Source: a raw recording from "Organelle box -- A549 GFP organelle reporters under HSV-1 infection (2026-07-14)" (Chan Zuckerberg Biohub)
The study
Live A549 human lung adenocarcinoma cells, each well carrying one GFP-tagged organelle marker, are left uninfected or infected with mCherry-tagged herpes simplex virus 1 (HSV-1) at MOI 3 and imaged on a spinning-disk confocal every 3 h.

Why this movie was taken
It is an uninfected control field for the MAP1LC3B marker (18 control and 32 infected fields), for comparison with infected wells; it was not chosen for any event. Top left: GFP-tagged MAP1LC3B, a marker for autophagosomes, as a maximum projection that may not span the cells' whole depth. Top right: label-free phase, one plane. Bottom left: the virus's mCherry channel, one plane; no virus was added here. Bottom right: Hoechst (DNA), one plane. Seven frames, at 0, 3, 6, 9, 12, 15 and 18 h after virus was added to the infected wells; 0.351 µm per pixel. Cells can move, divide or detach unseen between frames. Fluorescence is shown at gamma 0.7 with fixed contrast, and the brightest parts can saturate. Bleaching, drift and focus are uncorrected. Fields of one well may overlap and are not independent replicates.

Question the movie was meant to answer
Without infection, do the GFP-MAP1LC3B pattern, cell shape, cell number and nuclei change over 18 h, and if so how?

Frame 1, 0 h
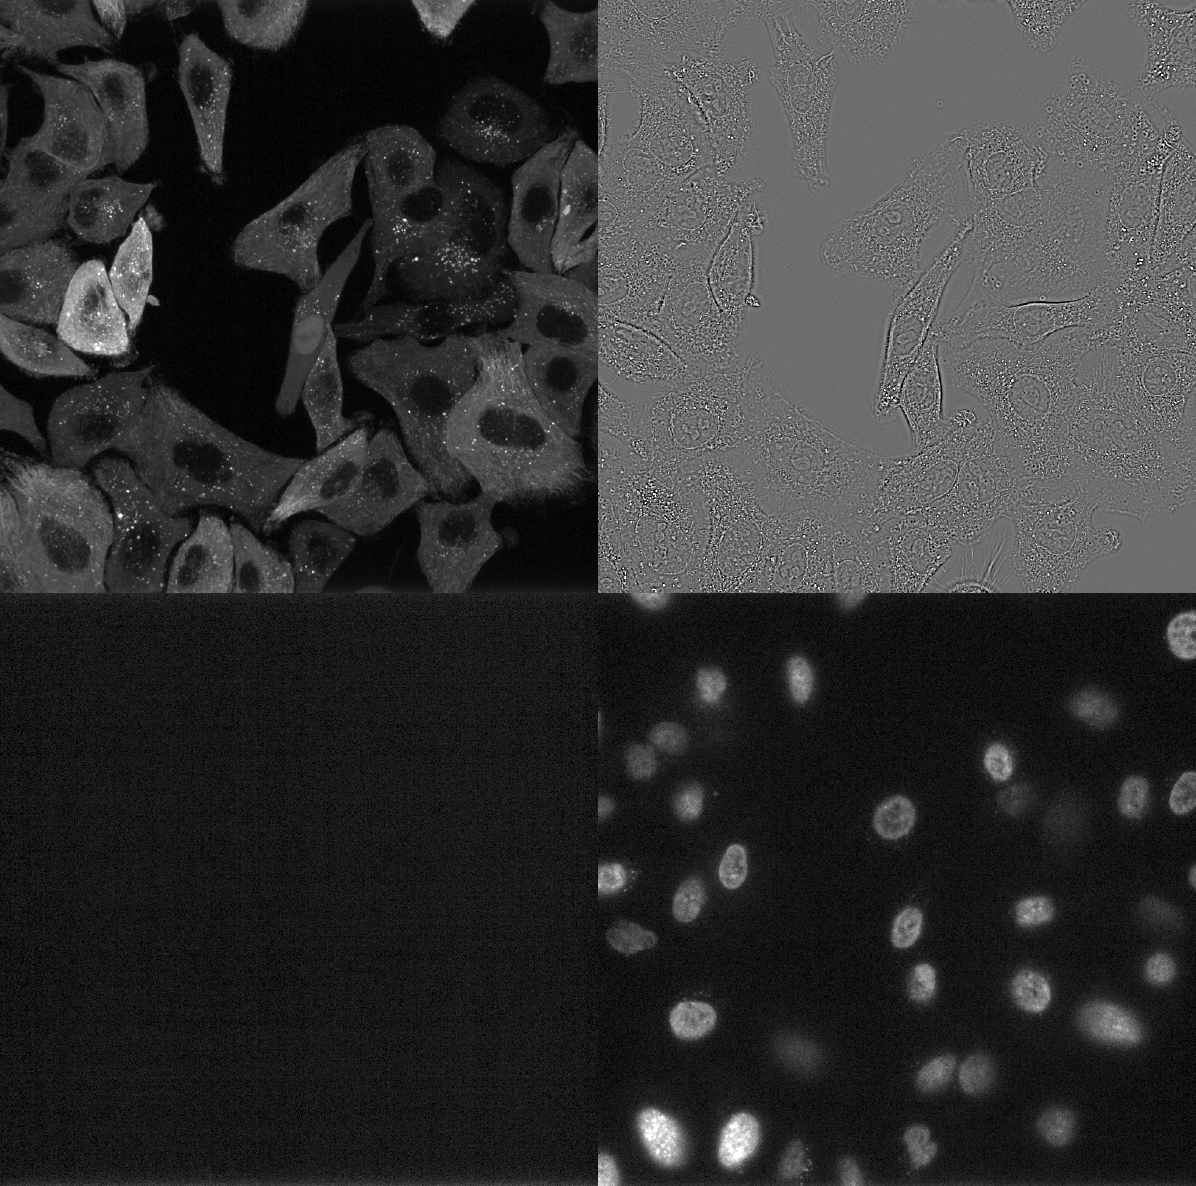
These A549 cells are carrying out basal autophagy, the recycling that continues even in fed, uninfected cells. MAP1LC3B (LC3) is normally soluble; when autophagy machinery joins it to the lipid phosphatidylethanolamine, it coats growing autophagosome membranes. The autophagosomes then fuse with lysosomes, where acid quenches GFP and enzymes digest the cargo. Puncta therefore reflect the balance between formation and clearance, not the rate of flux. From other work, HSV-1 can suppress autophagy through ICP34.5, which binds Beclin 1, so this field shows how far LC3, shape and number drift without virus.

At 0 h most LC3 is diffuse in the cytoplasm, with darker nuclei and scattered puncta. Several cells, notably in the upper right cluster, gather many puncta beside the nucleus, probably where autophagosomes travel along microtubules toward lysosomes. Reporter level varies widely, and one slender central cell has more LC3 in its nucleus than its cytoplasm and few puncta; LC3 is known to shuttle through nuclei. Faint fibrous signal in some spread cells may be LC3 associated with the cytoskeleton.

The cells are attached and spread, with open space left to migrate into. Their nuclei are mostly smooth, oval and in interphase, one is lobed, and no clear mitosis is visible. The mCherry channel shows no viral signal, as expected.

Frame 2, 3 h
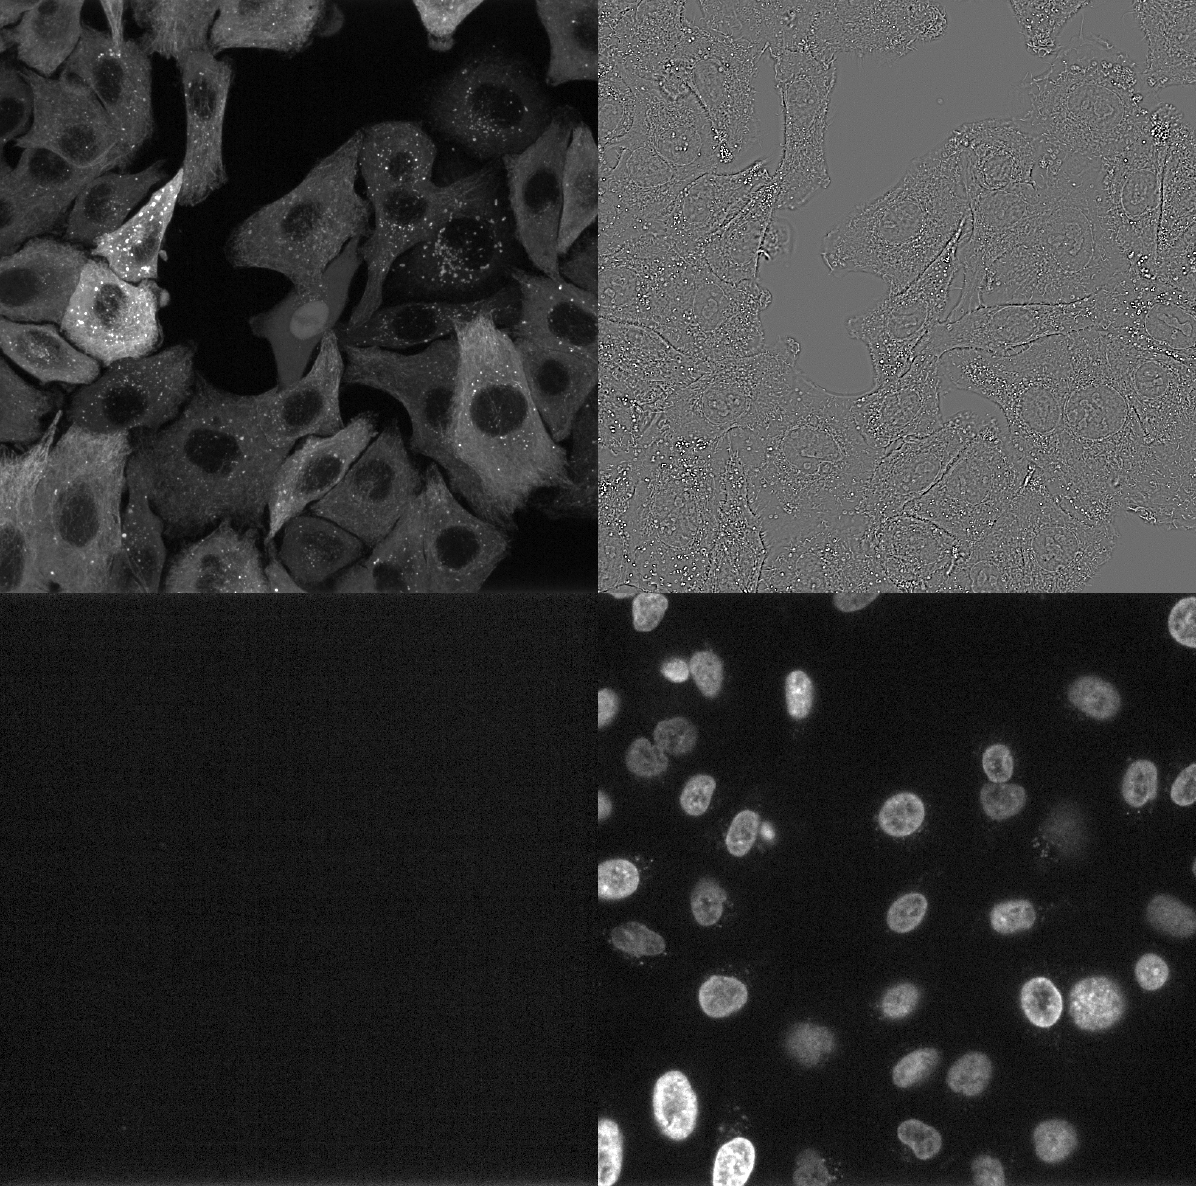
Basal autophagy continues while these uninfected cells crawl and spread. The slender central cell has broadened into open space, probably by actin-driven protrusion, and still holds more LC3 in its nucleus than its cytoplasm, so that pattern did not depend on its narrow shape.

LC3 puncta change cell by cell rather than across the field. One high-expressing cell on the left edge of the gap is now tapered and packed with large puncta, from more formation, slower clearance or reporter aggregation. In the large upper-right cell the cluster has spread into an arc beside the nucleus. Hoechst dots lie near it, possibly dye in lysosomes or mitochondrial DNA.

Most nuclei remain smooth interphase ovals, and their crisper chromatin probably reflects better focus. I see no clear mitosis. Two bright Hoechst bodies now lie beside nuclei on the left. The upper, about 9 µm long, lies in a granular, refractile patch and matches a dark, LC3-poor oval, so it may be the nucleus of a small rounded cell lying against its neighbour. The lower, about 6 by 4 µm and just outside the tapered cell's edge, may be condensed DNA from a dying cell, though drifting debris is possible. mCherry remains blank.

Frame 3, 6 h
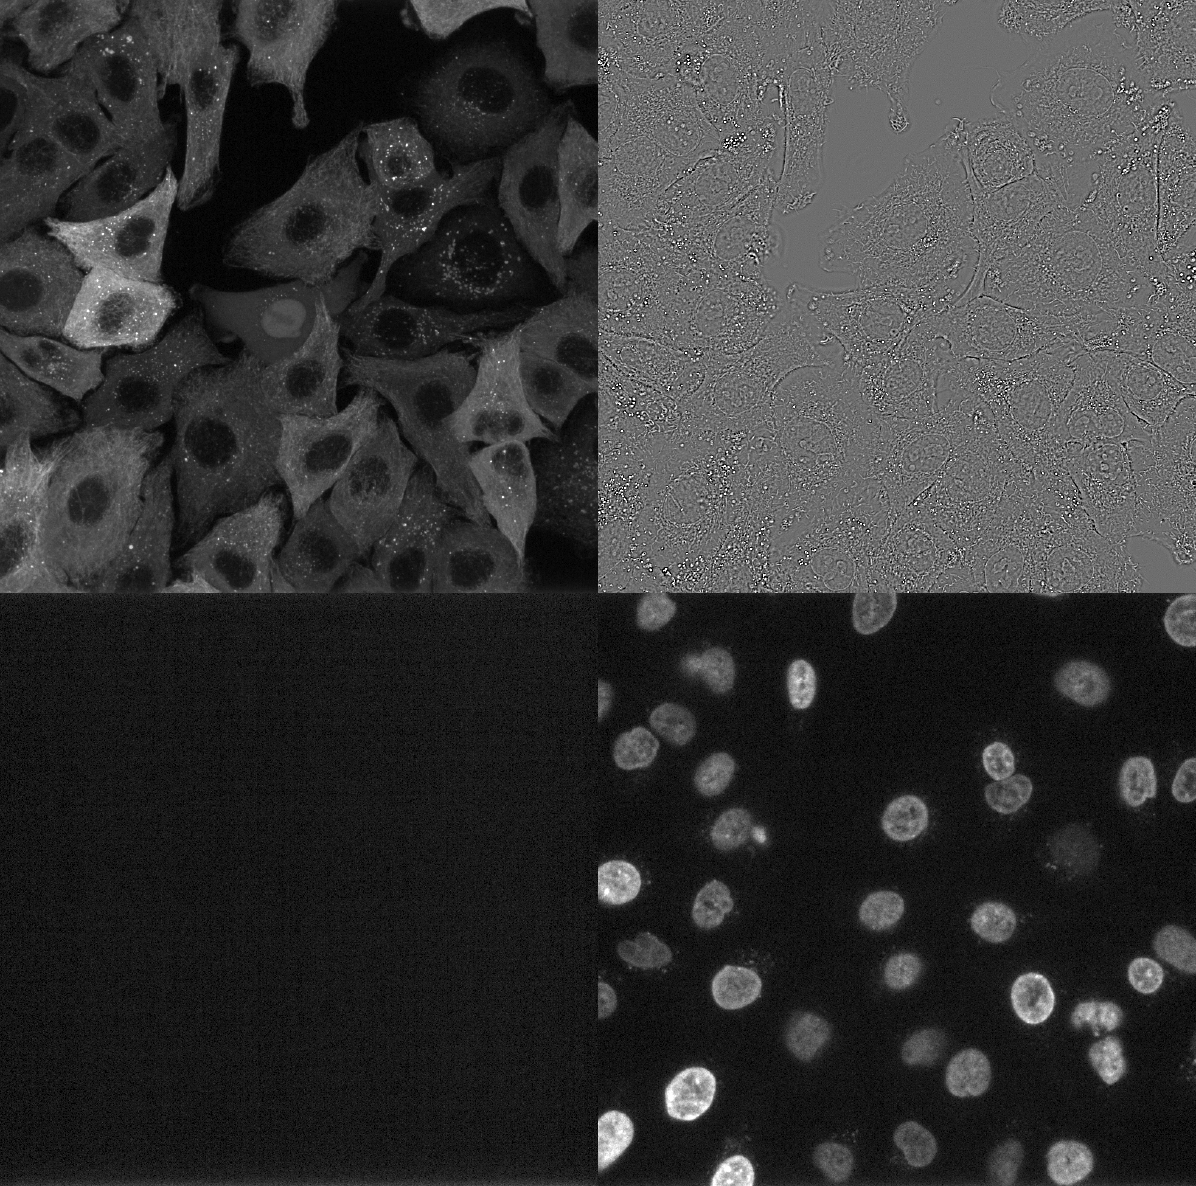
One uninfected cell has divided. At 3 h the bright, spread cell right of centre had a large, speckled nucleus, in hindsight probably G2 or early prophase. In its place now sit two smaller, similarly bright LC3-positive cells, so rounding, segregation and respreading fell between frames. The daughter nuclei are still irregular; the upper is lobed, with small Hoechst-positive bodies facing its sister. Reassembly of the nuclear envelope around unevenly gathered chromosomes could explain this, and lagging chromosomes or micronuclei are possible.

The tapered, puncta-packed cell at the gap has broadened and its LC3 is mostly diffuse. Its large puncta were therefore reversible, probably cleared by lysosomes or no longer being formed, which weakens stable aggregation as an explanation. The bright Hoechst body beside it persists without nuclear collapse. In contrast, the small cell in the upper-right cluster has gained puncta, so autophagosome load is still shifting cell by cell.

The central cell keeps its nuclear LC3 while spreading further into the gap. mCherry remains blank.

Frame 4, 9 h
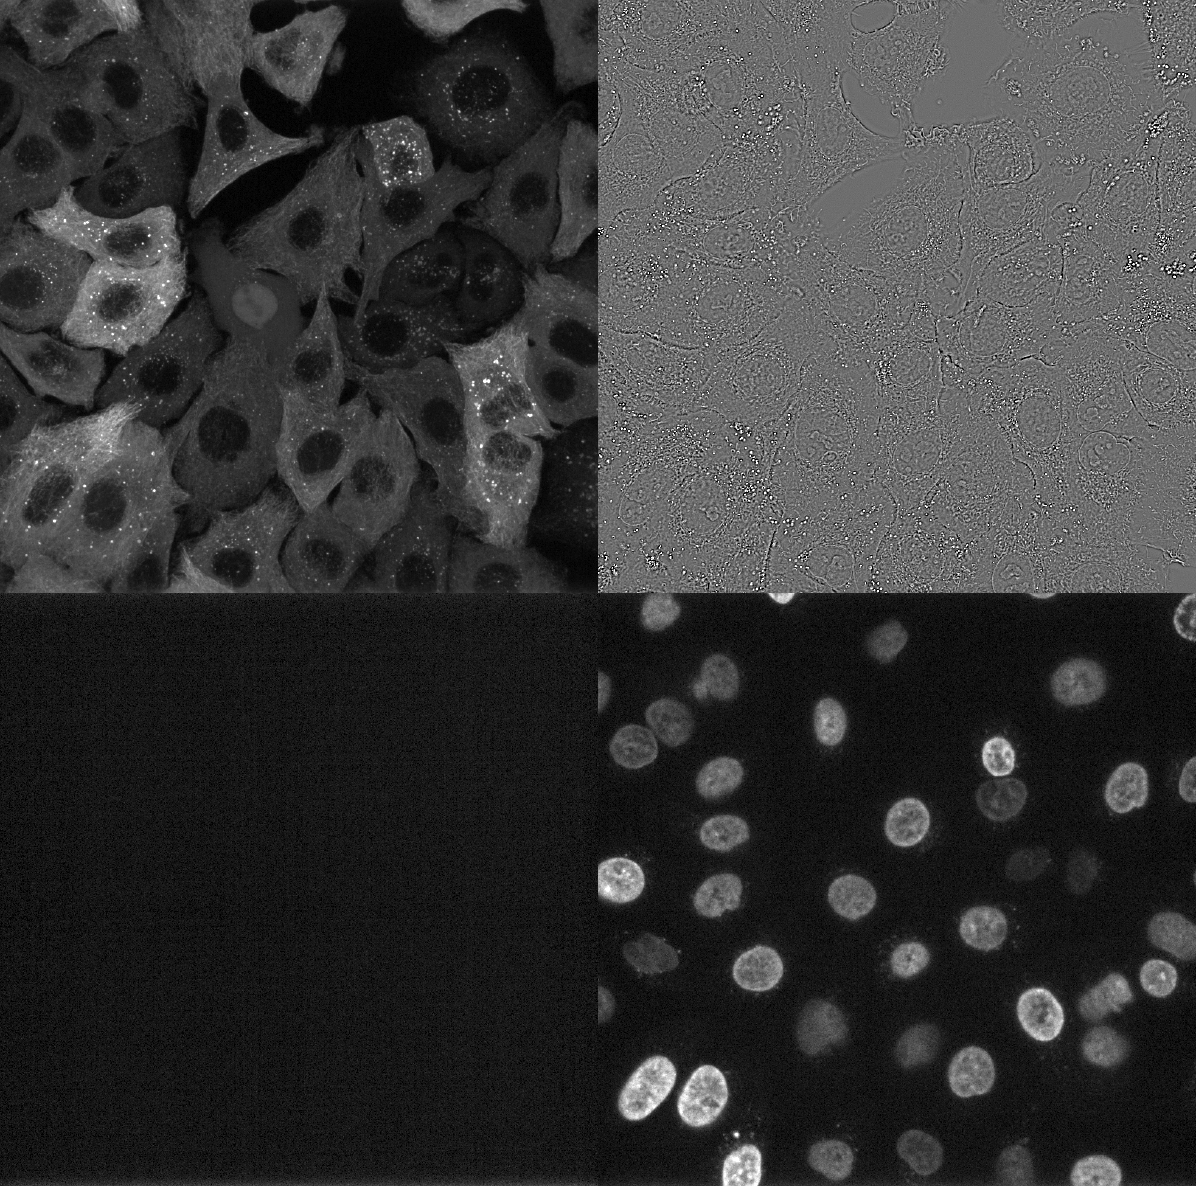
A second uninfected cell has divided. The LC3-dim cell with the perinuclear arc, in the upper-right cluster, had one large, faint nucleus at 6 h; two smaller, similarly faint nuclei now sit there. A dark boundary already separates two rounded sister cells, and each holds its own group of LC3 puncta, so the mother's autophagosomes were probably shared out. Mitosis again fell between frames, and I cannot tell whether the final cut between them is complete.

The earlier daughters are re-forming interphase nuclei: the lower has become rounder, while the upper remains lobed. The small Hoechst bodies between them are no longer distinct. Both daughters now hold large LC3 puncta, more in the upper, and the bright pair at the gap has regained puncta too, so autophagosome load rises and falls within hours. New formation or slower clearance would look alike.

Cells are also closing the gap: one sends a protrusion across it, and the nuclear-LC3 cell has moved into it. The bright Hoechst body beside the upper cell of the bright pair has disappeared, leaving a healthy-looking nucleus, which favours debris over death of that cell, though a focus change could hide it. The other body, at upper left, persists as a small, dimmer nucleus-like shape against its neighbour. mCherry stays blank.

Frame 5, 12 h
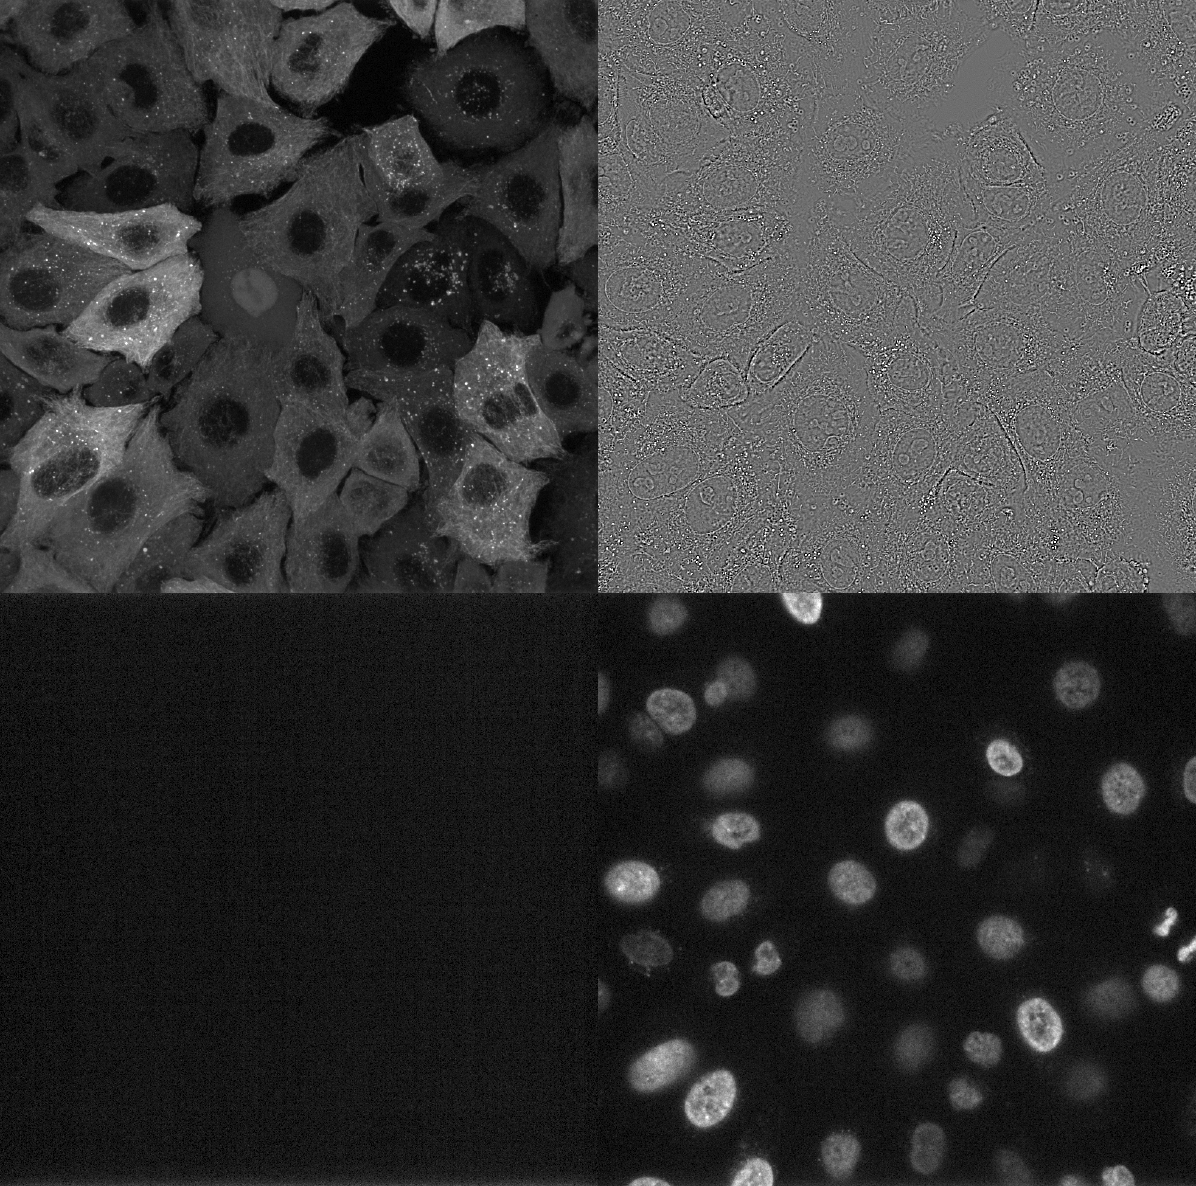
The uninfected cells are proliferating briskly, and mitosis is now caught directly. At the right edge, the nucleus seen there at 9 h has become two compact chromosome masses, consistent with anaphase or telophase. Two other nuclei, one below the bright pair and one in the lower centre, have each been replaced by two small, irregular nuclei in smaller, rounder cells, probably in early G1. Single cells at the top and bottom edges have also become pairs, each split by a cleft. Further pairs of faint nuclei in the upper-right cluster and at upper left suggest two more divisions.

The LC3-dim sisters that divided by 9 h remain separate, each with its own puncta, most of the larger ones in one. Both may have inherited autophagosomes and then differed in formation or clearance. The earlier lobed daughter keeps its misshapen nucleus but has fewer large puncta, so LC3 load still fluctuates cell by cell.

Migration and respreading have nearly closed the central gap, and the nuclear-LC3 cell keeps its pattern. mCherry remains blank.

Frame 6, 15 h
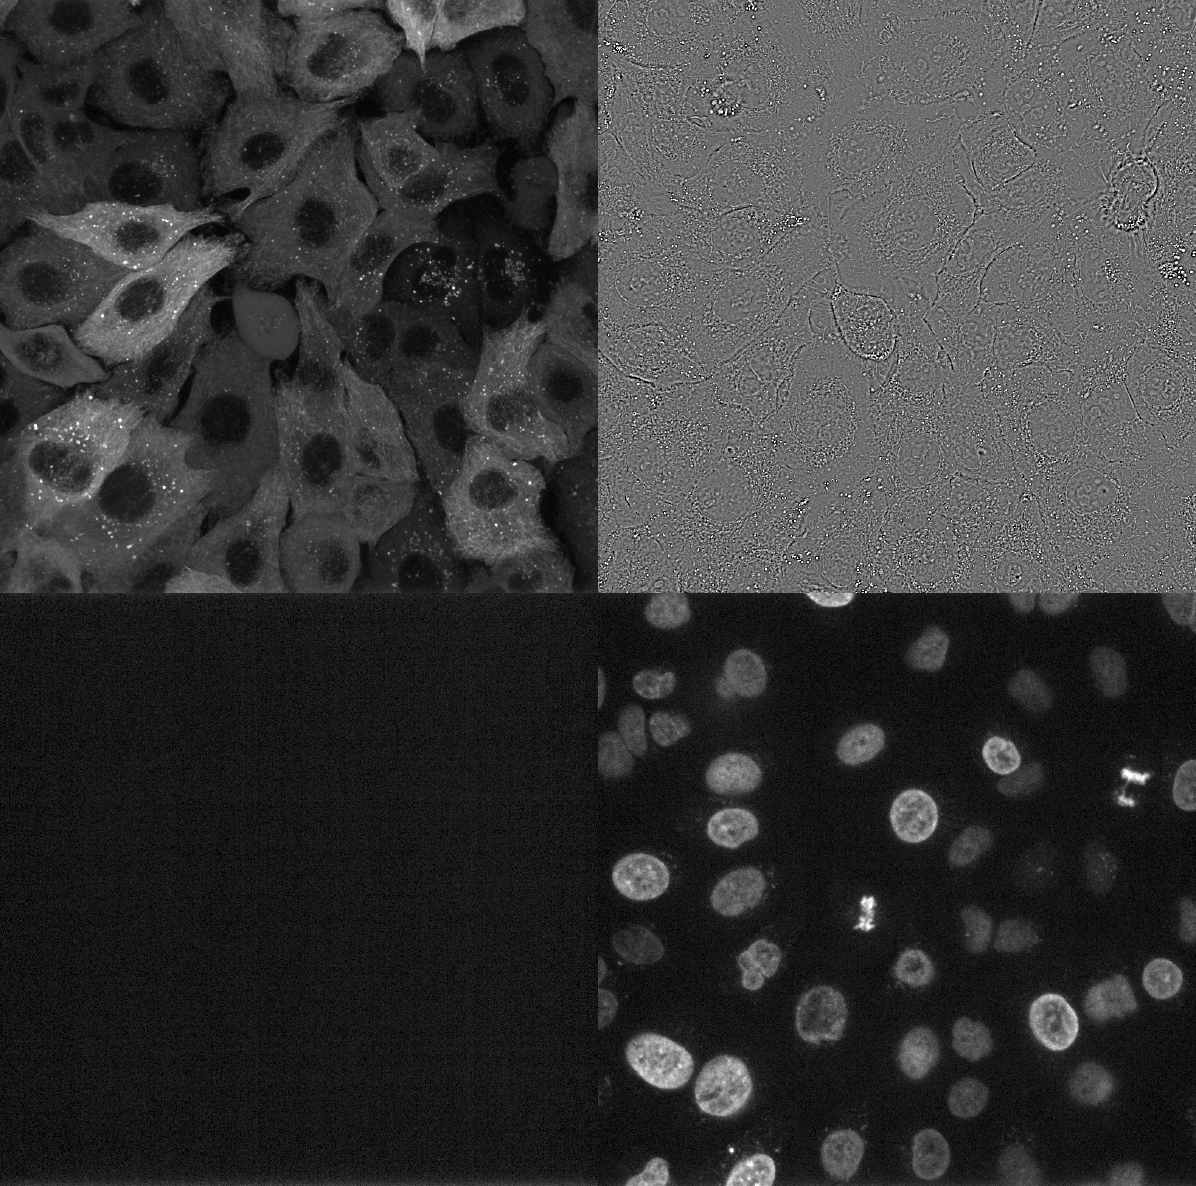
Division now dominates this uninfected field. The nuclear-LC3 cell has entered mitosis: it has contracted into a compact body, its chromosomes form a tight plate, consistent with metaphase seen edge-on, and LC3 fills it almost evenly. Nuclear-envelope breakdown would explain that, mixing the nuclear and cytoplasmic pools. Another rounded cell, in the upper right, has two separating chromosome masses in anaphase, with a faint thread between them that could be a bridge or lagging chromatin.

Paired smaller nuclei replace the large upper-right nucleus and one right of centre, with another probable division at upper left. The large cell's daughters both contain puncta and fill the open space there. The early-G1 pair below the bright cells, two separate rounded cells at 12 h, now appears as one spread cell: a single outline and continuous LC3 surround clustered nuclear lobes. Cytokinesis may have failed and the two rejoined, though one daughter lying over the other could look similar.

LC3 load still shifts independently: large puncta have accumulated in the bright lower-left cell and its neighbour, but declined in the lower-right bright cells and in the small, puncta-rich cell of the upper-right cluster, again without showing flux. mCherry remains blank.

